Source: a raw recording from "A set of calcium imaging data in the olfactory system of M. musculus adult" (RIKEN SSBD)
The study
Two-photon GCaMP imaging in living adult mice at several levels of the olfactory system (sensory neuron cell bodies, their axon terminals in glomeruli, mitral/tufted cells). The collection was made to compare activity during nasal airflow and during odors at several dilutions.

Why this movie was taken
It is trial 1 of repeated trials at airflow rate 200 (probably mL/min) in field anterior2; the same field was also filmed at rates 50, 100 and 300. GCaMP (variant not recorded; brighter when calcium rises) reports activity in mitral/tufted cell dendrites in olfactory bulb glomeruli. Both panels show the same 509 x 509 µm field, 1.99 µm per pixel. Left: fluorescence in gray, fixed contrast. Right: dF/F against the mean of 0-9 s, 4 µm blur: black no change, red +30%, yellow +80%, white +150% or more, blue -25%, cyan -50%. 104 frames, 0.429 s apart, 3-frame running mean, 0.0 to 44.2 s of a 45 s recording. Airflow times are not recorded; an onset near 13 s is only inferred from other sampled trials, and the offset is unknown. No motion or bleaching correction; sniffs are not resolved, and fast flicker or banding may be aliasing.

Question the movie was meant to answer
Does the calcium signal in this field change during the recording, and if so when, where and in which direction?

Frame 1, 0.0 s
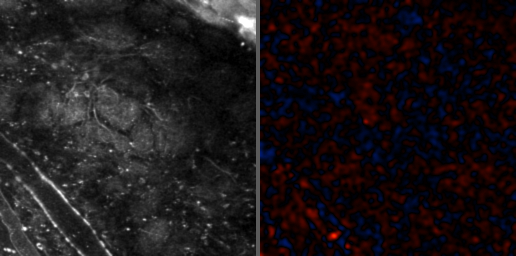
In the olfactory bulb, mitral and tufted cells send apical dendrites into glomeruli, where sensory axons carrying the same odorant receptor release glutamate onto them. Local interneurons and centrifugal inputs restrain that excitation, so dendritic calcium can rise or fall. GCaMP shows these dendrites as rounded, faintly textured tufts, clustered near the field's centre and crossed by thin processes that are probably dendritic branches. Between them lie dim periglomerular tissue and scattered bright specks, possibly autofluorescent, and a large surface vessel runs past as a dark lumen with bright walls.

The experiment probes whether nasal airflow alone drives this circuit. In other work, many sensory neurons respond to air pressure as well as odor, and airflow also sets the timing of the input, so glomeruli could differ in whether they are excited, suppressed or indifferent.

At present the dendrites appear to be at rest, probably before airflow begins. Changes are weak and mottled, and no glomerulus stands out as a filled, uniform domain; the slight rise over part of the central cluster is too faint to call activity. This frame also belongs to its own baseline, so near-zero change means typical of the early period, not silent. The strongest spot hugs the vessel wall, where slight tissue movement is likelier than neuronal calcium.

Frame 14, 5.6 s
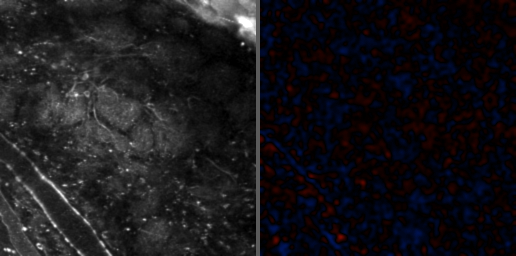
The mitral and tufted dendrites stay at rest through the first 5.6 s. No glomerulus gains or loses calcium as a filled domain, and the weak patches change place and sign from moment to moment. The faint rise over the central cluster at the start did not hold, so it was probably noise or brief spontaneous fluctuation rather than a response. Mitral and tufted cells often fire with breathing even without odor, but a calcium rhythm that fast would be blurred out here, so a flat trace means steady average activity, not silence.

The only structured change follows the large vessel, where thin strips of apparent loss run beside strips of gain along the wall and reverse over time. That supports the earlier reading of slight wall movement, probably from pulsation, breathing or small changes in diameter. The tufts keep their outlines and brightness, giving a stable reference for any later airflow response.

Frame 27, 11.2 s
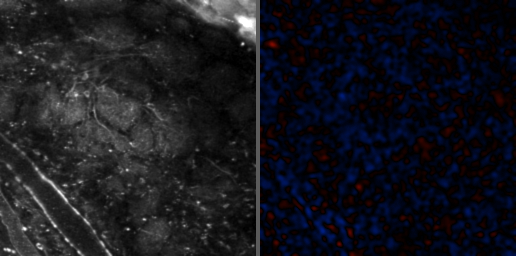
The mitral and tufted dendrites remain near their resting calcium level up to 11.2 s, with no glomerulus brightening or dimming as a unit. The last frames fall outside the 0-9 s baseline, so they test its stability independently, and the tufts still match it. The tissue leans very slightly positive around 8.6-9.4 s and slightly negative by 11.2 s, but this spreads across glomeruli and the tissue between them. A small shift in focus, or diffuse neuropil or brain-state fluctuation, fits better than receptor-specific input, and the dip is too weak to call inhibition.

The vessel wall again gives the clearest change: a strip of gain appears at 9.4 s, lies beside a strip of loss at 10.3 s, and has largely gone by 11.2 s. Such paired, reversible edges indicate brief displacement of the wall, probably from breathing or a change in vessel diameter. A small spot of gain among the bright specks at the field's edge is too isolated to be a glomerular response.

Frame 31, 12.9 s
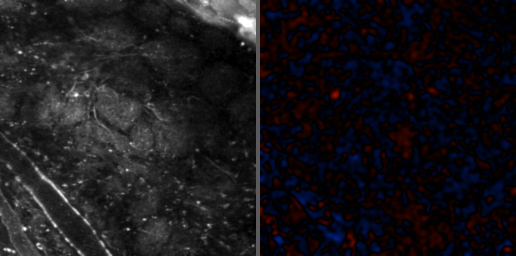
The mitral and tufted dendrites may be starting to leave rest, but weakly and in only a few places. The slight tissue-wide dip lifts after 11.6 s. By 12.4-12.9 s, one small round glomerulus at the edge of the central cluster holds a faint, fairly filled rise, and a diffuse rise appears near the isolated tuft lower in the field. Most neighbours stay near baseline, and a rise over the cluster's outer tuft at 12.4 s is already weaker, so this is at most a hint of glomerulus-specific excitation. It comes close to the inferred airflow onset, but the timing alone cannot assign a cause.

The clearest gain is a bright point beside the branching dendrites, which strengthens steadily from 12.0 s. It could be calcium in a small soma or dendritic segment, but a bright speck moving slightly would look similar. Renewed loss along the vessel wall shows that displacement is happening now. Persistence and filling of whole tufts would favour a neuronal response.

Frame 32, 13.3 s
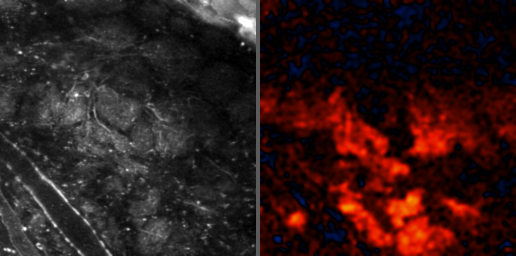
Mitral and tufted dendrites in many glomeruli have now been excited almost together: between 12.9 and 13.3 s, calcium rises about 20-50% and fills whole tufts. The isolated lower tuft, its neighbour and a band beside the vessel respond most, while the outer tufts of the central cluster rise about 10-25%. These tufts also brighten in raw fluorescence without shifting, so vessel-type displacement cannot explain the change.

The upper field is still flat, but the response stops along a level line across the whole field rather than at glomerular borders. That is what a line scan would record if input switched on part-way through one frame, so the upper glomeruli have probably not yet been sampled. The large textured central tuft and the small round glomerulus beside it are different: they stay near baseline while tissue scanned at the same moment already rises, so their excitation is weaker or slower. The small glomerulus's earlier faint rise has not grown, so it was not the start of this response.

Such abrupt, shared onset suggests common sensory drive, probably the airflow, through pressure-sensitive sensory neurons releasing glutamate. Trace odor in the air or a change in sniffing could also contribute. The running mean spreads the onset over about a frame either side.

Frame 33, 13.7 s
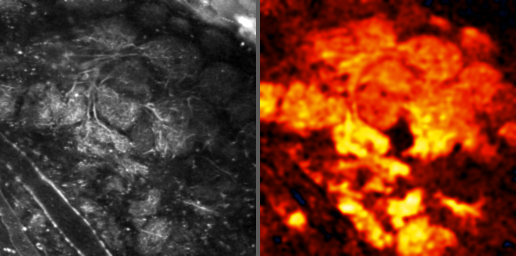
Excitation has reached nearly every glomerulus in view within one frame. The lower tufts, sampled first after the onset, climb to about 75-95% above baseline, while upper tufts that were flat at 13.3 s now fill to roughly 35-50%. Apical dendrite branches over the cluster also sharpen in raw fluorescence, so calcium is rising in the shafts as well, probably from spikes travelling along them.

The apparent upward spread is therefore mostly line-by-line scanning of a sudden, shared onset, softened by the running mean. Scanning cannot explain the large textured central tuft, at about 35%, because tufts beside it at the same level rose first and higher; its receptor input may be weaker or slower.

The small round glomerulus stays at baseline, sharply bounded by active neighbours. That argues against a focus or brightness artifact and suggests that this glomerulus lacks effective drive, or that local inhibition cancels it.

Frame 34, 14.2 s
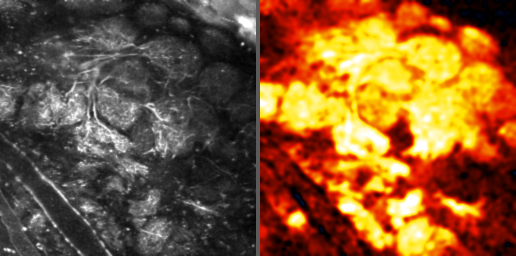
Excitation is nearing its height in mitral and tufted dendrites across the whole field. The upper glomeruli climb from roughly 35-50% to 75-115% above baseline, and the lower tufts gain nearly as much, from about 75-95% to 110-125%. Upper and lower glomeruli thus follow one course about a frame apart, as scan order predicts. The running mean makes an abrupt rise look gradual: most of the underlying rise was probably complete within a frame or so of onset, so this frame need not mean that drive is still growing.

The tuft at the lower end of the branching dendrites and the tuft across the small round glomerulus now reach about 120-130%, the strongest responses here. The shafts themselves carry about 75-95%, which fits repeated spiking driven by sensory input. The large textured central tuft has reached only about 70%, so its drive seems weaker, not merely later.

The small round glomerulus gains only a faint rise, which could be light scattered from its active surroundings. Small dark gaps between responding tufts are probably juxtaglomerular cell bodies without GCaMP or without a response.

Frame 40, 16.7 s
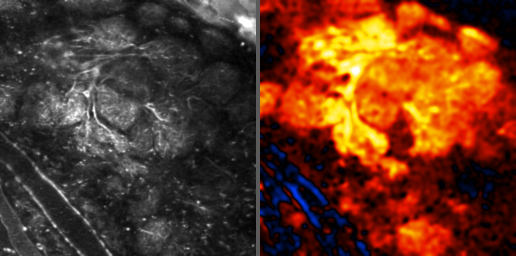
Excitation peaks near 14.6 s, with many tufts above 120-150%, and then subsides, so the onset response is a transient. Decay differs between glomeruli: most lower tufts lose the greater part of their gain by 16.7 s, although the isolated lower tuft still holds about 50%, while the branching apical dendrites, their attached tuft and the uppermost tuft remain about 60-95% above baseline. These differences last for seconds, so scan order cannot explain them; they probably reflect differences in sustained input, local inhibition or indicator load. Sensory adaptation, synaptic depression and periglomerular inhibition could all curb firing even if air still flows.

The large textured central tuft peaks lower, near 90%, and falls early, to about 60% by 15.4 s. The small round glomerulus rises to about 40-47% around 15.0-15.4 s, after its neighbours peak, then fades. It does the same in repeat trials, so this is a late, modest response of its own rather than scattered light.

The large vessel begins to widen, its two walls moving apart from about 46 to 49 µm by 16.7 s. Opposite movement of the walls points to dilation rather than a sideways shift of the tissue, though slight focus drift may add to it.

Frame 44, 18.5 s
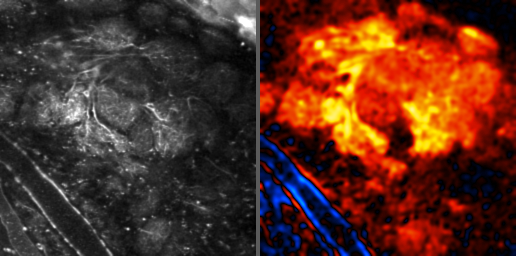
Calcium keeps draining from most mitral and tufted dendrites, but more slowly than just after the peak, and glomeruli separate further. The uppermost tuft slips to about 70% above baseline, the large textured central tuft and the isolated lower tuft to about 30%, while the small round glomerulus returns nearly to rest. The branching dendrites and their tuft decline less, to about 50-60%. The tuft across the small glomerulus from them holds, even edging up to about 70-75% by 18.5 s, so passive indicator decay cannot explain it; some sensory drive or local recurrent excitation probably continues there.

The large vessel is now clearly dilated, from about 46 µm before the response to about 51 µm, because both walls have moved outward: loss deepens where they had lain, and gain appears along their outer sides. Beginning seconds after the neuronal onset, this fits neurovascular coupling, in which active neurons and astrocytes signal vascular muscle to relax; in the olfactory bulb, surface arterioles dilate after the deeper ones (PMC8270975). Whether this vessel is an arteriole is not shown, and a systemic change in blood flow remains possible.

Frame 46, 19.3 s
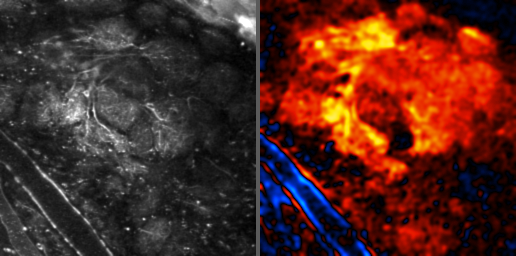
Excitation is now fading again in the tuft across the small round glomerulus, from about 75% to 50% above baseline. Its earlier hold was therefore a brief plateau or small rebound, not lasting drive. The outer tuft beside the branching dendrites and the large textured central tuft also lose calcium, to about 35% and 20-25%, and the branching dendrites with their attached tuft slip to about 40-50%. Only the uppermost tuft of the cluster holds, at about 75%. Sustained activity therefore differs between glomeruli, perhaps with the slowness of adaptation or the strength of local inhibition, though slower calcium clearance, or breathing-linked input caught at different moments of the scan, could also contribute.

The small glomerulus slips to baseline or just below it. Lateral inhibition from its active neighbours is possible, but nearby dim tissue also dips slightly, so a local focus or blood-volume change fits as well. The large vessel keeps its dilated pattern, with slightly stronger gain outside its wall.

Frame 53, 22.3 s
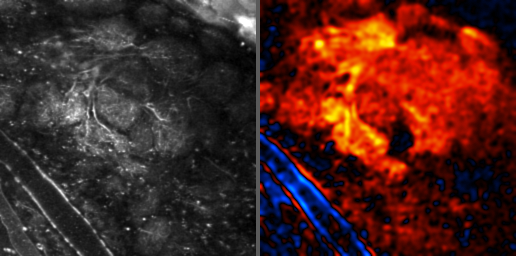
Excitation persists in most mitral and tufted dendrites about 9 s after onset, now declining only slowly, so this looks like a lower, maintained phase following the large transient. The uppermost tuft slips from about 75% to 60-65% above baseline, mainly after 20.6 s. The branching dendrites and their tuft dip around 20.2-20.6 s, recover by 21.5-21.9 s and end close to where they began. Slow indicator decay cannot produce that recovery, which suggests that some synaptic drive continues, probably with airflow still on.

The isolated lower tuft does the reverse, strengthening modestly to about 30% by 20.2 s and then fading to about 15% by 22.3 s. Glomeruli may be fluctuating independently, but breathing-locked calcium sampled at different scan phases could create the same opposition.

The small round glomerulus stays at or slightly below baseline. Persistence makes lateral inhibition somewhat more plausible, but nearby dim tissue remains low too, so focus or blood volume is not excluded. The vessel still appears dilated.

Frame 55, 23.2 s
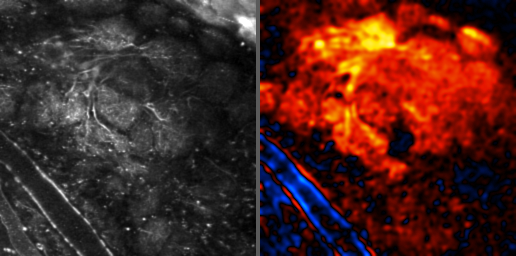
Excitation in the mitral and tufted dendrites is rising and falling around a maintained level rather than simply fading. The uppermost tuft recovers from about 60% to 80% above baseline, reversing its recent decline, and the small tuft at the cluster's far upper edge strengthens with it. Over the same second, the lower branching dendrites and their attached tuft fall to about 30-40%, and the tuft across the small round glomerulus also weakens. The large textured central tuft barely changes.

The renewed gain implies continuing synaptic drive, probably from airflow or breathing. The split follows height in the field, with upper tufts rising and lower ones falling. Through this maintained phase most tufts swing with a cycle of about 3.4 s, and its crest arrives progressively later in tissue scanned later, by about half a cycle across the responding area. Breathing-locked calcium at roughly 2 breaths per second, sampled line by line, would produce that pattern, so this is likelier than independent fluctuation between glomeruli, although breathing was not recorded.

The small round glomerulus fills more evenly with a slight loss, while nearby dim tissue changes little. That modestly favours local inhibition or withdrawn input, although the dip remains shallow. The vessel keeps its dilated pattern.

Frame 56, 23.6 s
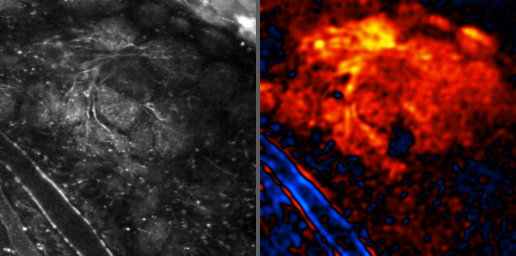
Calcium ebbs slightly further in mitral and tufted dendrites at every height of the field, now including the uppermost tuft, which slips from about 80% to 70% above baseline. The lower branching dendrites and their attached tuft fall to about 20-35%, and the tuft across the small round glomerulus to about 20-25%, while the shaft above them stays brighter. Breathing-locked calcium sampled at different scan phases raised some tissue while lowering the rest a moment ago; a loss shared by upper and lower tufts fits that less well. It could be the first sign of weakening sensory drive, but one small step in a running mean cannot show that airflow has stopped; a steeper, continued shared fall would support it.

The small round glomerulus dips slightly more, but this time the dim tissue below and beside it dips too. That restores a shared focus or blood-volume change as an equal explanation to local inhibition. The vessel's dilated pattern is unchanged.

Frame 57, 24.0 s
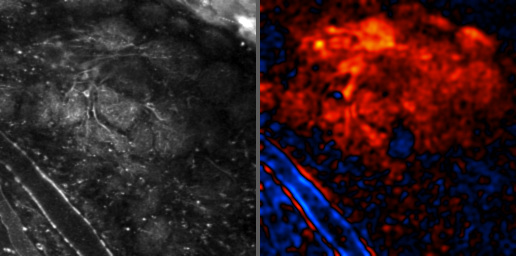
Excitation is now waning across all the responsive glomeruli, including the uppermost tuft, which drops from about 70% to 45% above baseline in one frame. The small tuft at the far upper edge falls with it, the shaft of the branching dendrites slips to about 20-35%, and the tuft across the small round glomerulus falls to roughly 10%. Opposite scan phases cannot explain the pattern, because upper and lower tissue fall together. The shared loss begun in the last frame has become steep, so sensory drive is weakening, perhaps from airflow ending or a change in breathing. Lower tufts run ahead of upper ones, as at onset and as scan order predicts. The uppermost tuft has rebounded from a mild dip before, so the decline must continue to be convincing.

The small round glomerulus sinks further, to about 8% below baseline and more than the tissue around it. Its deepening as neighbours quieten fits withdrawn input or lingering inhibition, though focus or blood volume may contribute. The vessel stays dilated.

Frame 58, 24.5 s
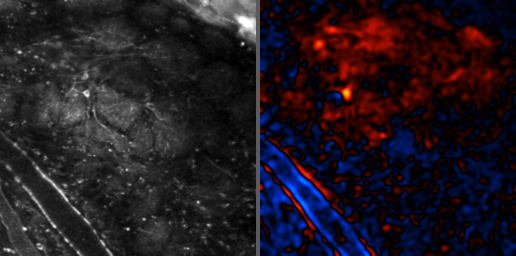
Mitral and tufted dendrites are losing their maintained excitation in nearly every glomerulus. The uppermost tuft falls from about 45% to 15-20% above baseline, the large textured central tuft keeps about 10%, and the lower tufts are within about 5% of rest. This second steep, shared drop makes a breathing fluctuation less likely. About 11 s after onset, it probably marks withdrawal of common sensory drive, perhaps airflow ending, with the running mean softening an abrupt stop. The maintained phase ends at this same time in repeat trials at this rate, as a timed stimulus would predict.

One bright, cell-like point where the dendrites branch, active throughout the response, strengthens again to about 65% while everything around it fades. A bright cell body just beside it dips below baseline instead. A small tissue shift could pair gain with loss, but the field does not jump at this moment and the same point brightens at the same stage in repeat trials, so a single juxtaglomerular cell responding to the end of input is likelier. It is not the point that strengthened before onset, which was its neighbour.

The small round glomerulus stays about 9% low, but surrounding tissue now dips slightly with it, weakening the case for selective inhibition. The vessel stays dilated.

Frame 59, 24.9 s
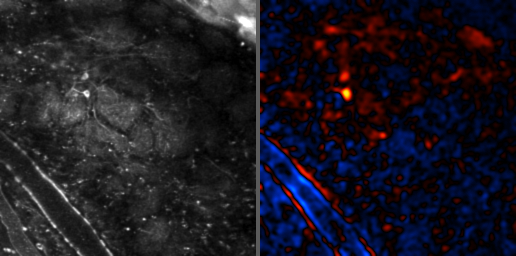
The mitral and tufted dendrites have almost finished returning to rest. The uppermost tuft falls from about 15-20% to 5% above baseline and the tissue above the large textured central tuft slips to rest, while the central tuft keeps about 5% and the small tuft at the far upper edge about 10-15%. The uppermost tuft stood near 70% only 1.3 s ago, so calcium clears quickly here. The long maintained phase therefore needed continuing drive, which has now probably been withdrawn.

The bright, cell-like point where the dendrites branch strengthens to about 80-90%, a second one above it rises to about 30-35%, and a thin process from the first gains too. The lower point brightens at this same stage in repeat trials, so a chance focus shift is unlikely. These are probably juxtaglomerular cells excited, or released from inhibition, as input stops. In other work, some juxtaglomerular neurons respond specifically to the end of an odor (PMC3578271).

The small round glomerulus stays about 9% low as faint loss spreads among its neighbours, so its dip is less distinctive. The vessel stays dilated.

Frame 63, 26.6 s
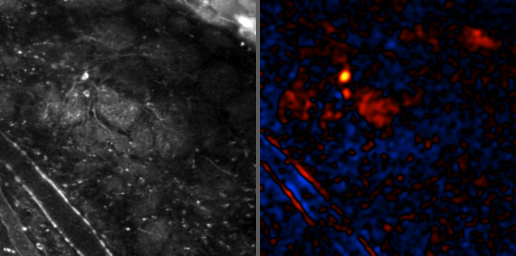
Most mitral and tufted dendrites are now near rest, but a few glomeruli turn active again, so the last note's "almost finished returning" was only partly right. The large textured central tuft, beside the dendritic branch point, had fallen to about 5% and now fills gradually to about 15-20% above baseline by 26.6 s, mostly in the last frame. A tuft on the cluster's other flank firms to about 10-15%, and the small far-upper tuft holds. Residual calcium cannot rise, so these tufts probably receive renewed drive or are rebounding from inhibition as input stops.

The two cell-like points trade places: the lower falls from about 80-90% to 30-35%, while the upper climbs from about 30-35% to 80-85%, each staying put. That favours separate calcium transients in two juxtaglomerular cells over a focus shift, which would tend to move both together.

The vessel's paired loss and gain shrink as it narrows from about 50 to 48 µm, so dilation is easing a couple of seconds after activity fell, consistent with neurovascular coupling.

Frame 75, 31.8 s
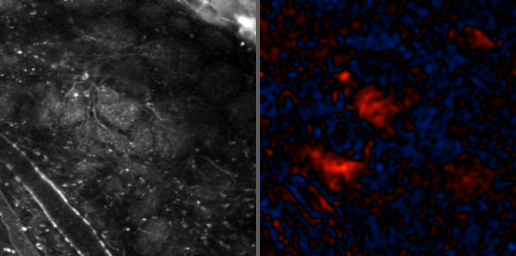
Selected mitral and tufted dendrites enter a slow, staggered second phase of activity while most glomeruli stay at rest. The large textured central tuft holds about 12-25% above baseline, strongest near 30.0 s. A band of tissue between the cluster and the large vessel rises from about 28.3 s to 25-30%, and a diffuse round glomerulus on the far side gains about 5-10% before weakening by 31.8 s. The flank tuft returns to rest by about 29 s. These gradual, separate courses, unlike the abrupt common onset, argue against airflow simply restarting. They recur at similar times in repeat trials at this rate, so they are probably a delayed consequence of the stimulus, such as slow release from inhibition or lingering local excitation, rather than chance spontaneous input.

The upper cell-like point stays near 90% until 29.2 s, then falls to about 30%, while its lower partner fades earlier. The same order, with the upper point peaking about 4 s after the main response ends, appears in repeat trials, which supports two juxtaglomerular cells with different delays.

The vessel returns to its starting width near 30 s, consistent with fading neurovascular demand. Related tissue movement could slightly affect the adjacent band, but hardly explains the distant tufts.

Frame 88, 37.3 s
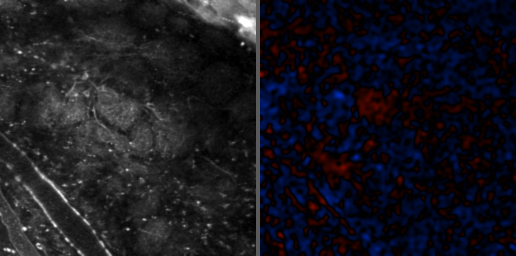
The mitral and tufted dendrites' second phase of activity passes through a few separate glomerular episodes and then mostly subsides by 37.3 s. The large textured central tuft climbs to about 25% above baseline by 33.0-33.5 s, while the band near the vessel has already weakened. The tuft then drops below 10%, and the band partly recovers before fading after 35.6 s. The diffuse far-side glomerulus was not finished, as the last note implied: it stays about 5-10% above baseline until about 35.6 s, then wanes. The small round glomerulus, low for much of the previous ten seconds, gains about 5-8% at 34.8-36.1 s, and the isolated lower tuft flares weakly only around 33.5 s.

Because each filled tuft keeps its own schedule, tissue movement or airflow shared across the field explains this poorly. The activity of the central tuft and band returns after the stimulus in repeat trials, so a slow aftereffect of the main response, shaped by local inhibition, is likelier there than chance input; the briefer, weaker episodes could still be spontaneous.

The upper cell-like point ends near rest, while the bright cell body just below it stays about 10-14% below baseline, from lower calcium or a slight focus shift. The vessel shows only flickering edges, with no renewed dilation.

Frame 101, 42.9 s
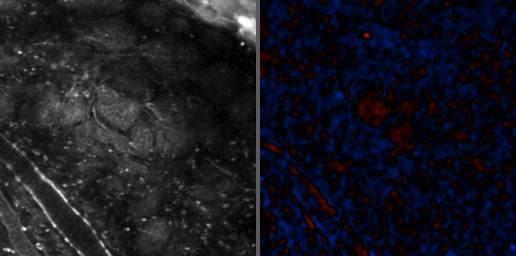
Mitral and tufted dendrites are now near rest in most glomeruli, but the second phase has not quite ended: faint activity keeps returning in the large textured central tuft. It fades by 39.1 s, refills to only about 6-10% above baseline at 40.3-40.8 s, drops out by 41.6-42.1 s and partly returns by 42.9 s. The same filled outline reappears each time, so weak recurrent sensory drive or local excitation is likelier than noise, although the amplitude is small.

The band near the vessel also gains slightly, to about 5-7% around 41.2 s, and fades by 42.1 s, and faint far-side gain appears near 40.8 s. Such near-coincidence weakens the last note's case for wholly separate schedules. Breathing-linked input sampled at changing phases could produce this coming and going, although slight focus movement may contribute.

The small round glomerulus goes from slight loss at 39.1 s to a faint gain at 42.9 s, too brief to call excitation. The bright cell body near the branching dendrites remains low, which could be lower calcium or slight drift. Thin gain along both vessel walls fits small wall movement and shows no renewed dilation.

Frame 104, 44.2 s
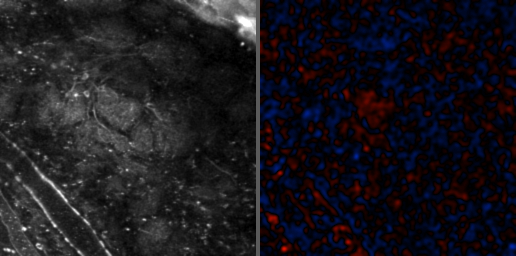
The mitral and tufted dendrites end the recording near rest in most glomeruli, with faint excitation still held in the large textured central tuft. That tuft stays about 5-10% above baseline throughout, little more than the noise but filling its outline, while the small round glomerulus keeps its faint gain only until 43.3 s. Their separation weakens the idea of shared breathing-linked input and favours continuing local or receptor-specific drive to the textured tuft. Faint gain around the lower end of the branching dendrites appears only at 44.2 s, when the whole map is noisier because fewer frames are averaged, and a paired gain and loss nearby suggests slight tissue movement, so it is not clearly excitation. The vessel-wall gain weakens, without renewed dilation.

Over the recording, calcium therefore rose abruptly and widely near 13 s, settled into a lower maintained phase, fell steeply around 24 s, then fluctuated weakly in a few glomeruli. Airflow onset and offset remain the likely causes of the two shared transitions, but neither was recorded. Inhibition is not established: the small round glomerulus dipped only about 6-9% for a few seconds after the fall, and the uppermost tuft settled a few percent below its baseline.

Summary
In the olfactory bulb, sensory axons excite mitral and tufted cell dendrites within receptor-specific glomeruli, while local interneurons restrain them. GCaMP showed these dendrites near rest until about 12.9 s. Calcium then rose abruptly at 13.3 s, filled nearly all glomeruli by 13.7 s and peaked near 14.6 s, with many tufts 120-150% or more above baseline. The apparent spread from lower to upper glomeruli is mostly scan order; only the large textured central tuft and the small round glomerulus truly lagged. Adaptation, synaptic depression or inhibition probably drove the early decay, which differed between glomeruli. A lower maintained phase followed, still about 60-80% in the uppermost tuft at 22-23 s; its swings fit breathing sampled line by line and imply continuing synaptic drive. Calcium fell steeply between about 23.6 and 24.9 s, probably because common input was withdrawn. From 26.6 s a few glomeruli became weakly active again, including the textured central tuft, which reached about 25% near 33 s and kept only 5-10% at 44.2 s. The large vessel widened from about 46 to 51 µm seconds after the neuronal onset and recovered by about 30 s.

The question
The movie answers clearly that calcium changes, when, and mostly where: it rises across nearly all visible glomeruli from 13.3 s (widespread at 13.7 s), remains raised at 22.3 s, and is close to rest by 24.9 s. The main direction is upward. The small round glomerulus is the exception, with a delayed rise of about 40-47% and a later dip of 6-9%; a similar dip follows in two repeat trials, but other glomeruli also undershoot slightly, so inhibition is not established. The cause is answered only partly, because airflow was not recorded. Two repeat trials at this rate show the same onset, the same decay and the same end near 24.5 s, as a timed stimulus would. In single trials at other rates the peak was similar, but the maintained phase was about half as strong at rate 100 and ended near 17 s at rate 50, which suggests that sustained drive depends on flow. Small late changes may include tissue movement.

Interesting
1. The small round glomerulus stayed flat at 13.7 s amid active neighbours, then rose about 40-47% near 15 s, as it did in every other trial compared. Its receptor input may be slow or insensitive to airflow, or inhibition may delay it. The response is real; the cause is uncertain. Imaging its sensory terminals, testing odors, and blocking GABA receptors would separate these.

2. Two cell-like points near the dendritic branch point brightened as the tufts quieted, one with thin processes at 24.9 s, the other peaking about 4 s after the main response ended. The sequence recurs in repeat trials, so I am fairly sure that these are juxtaglomerular cells, perhaps external tufted cells, responding to the end of input; such offset cells are known for odors (PMC3578271). Whether release from inhibition causes it is open. Stimuli of different durations and recordings would test this.

3. The large textured central tuft responded only moderately at onset, yet was repeatedly active after 26.6 s. Similar late activity follows the response in repeat trials at this rate and, more strongly, in one trial at rate 300, so a slow aftereffect of the stimulus is likelier than spontaneous input. No-airflow trials, sniff recording and naris occlusion would help.

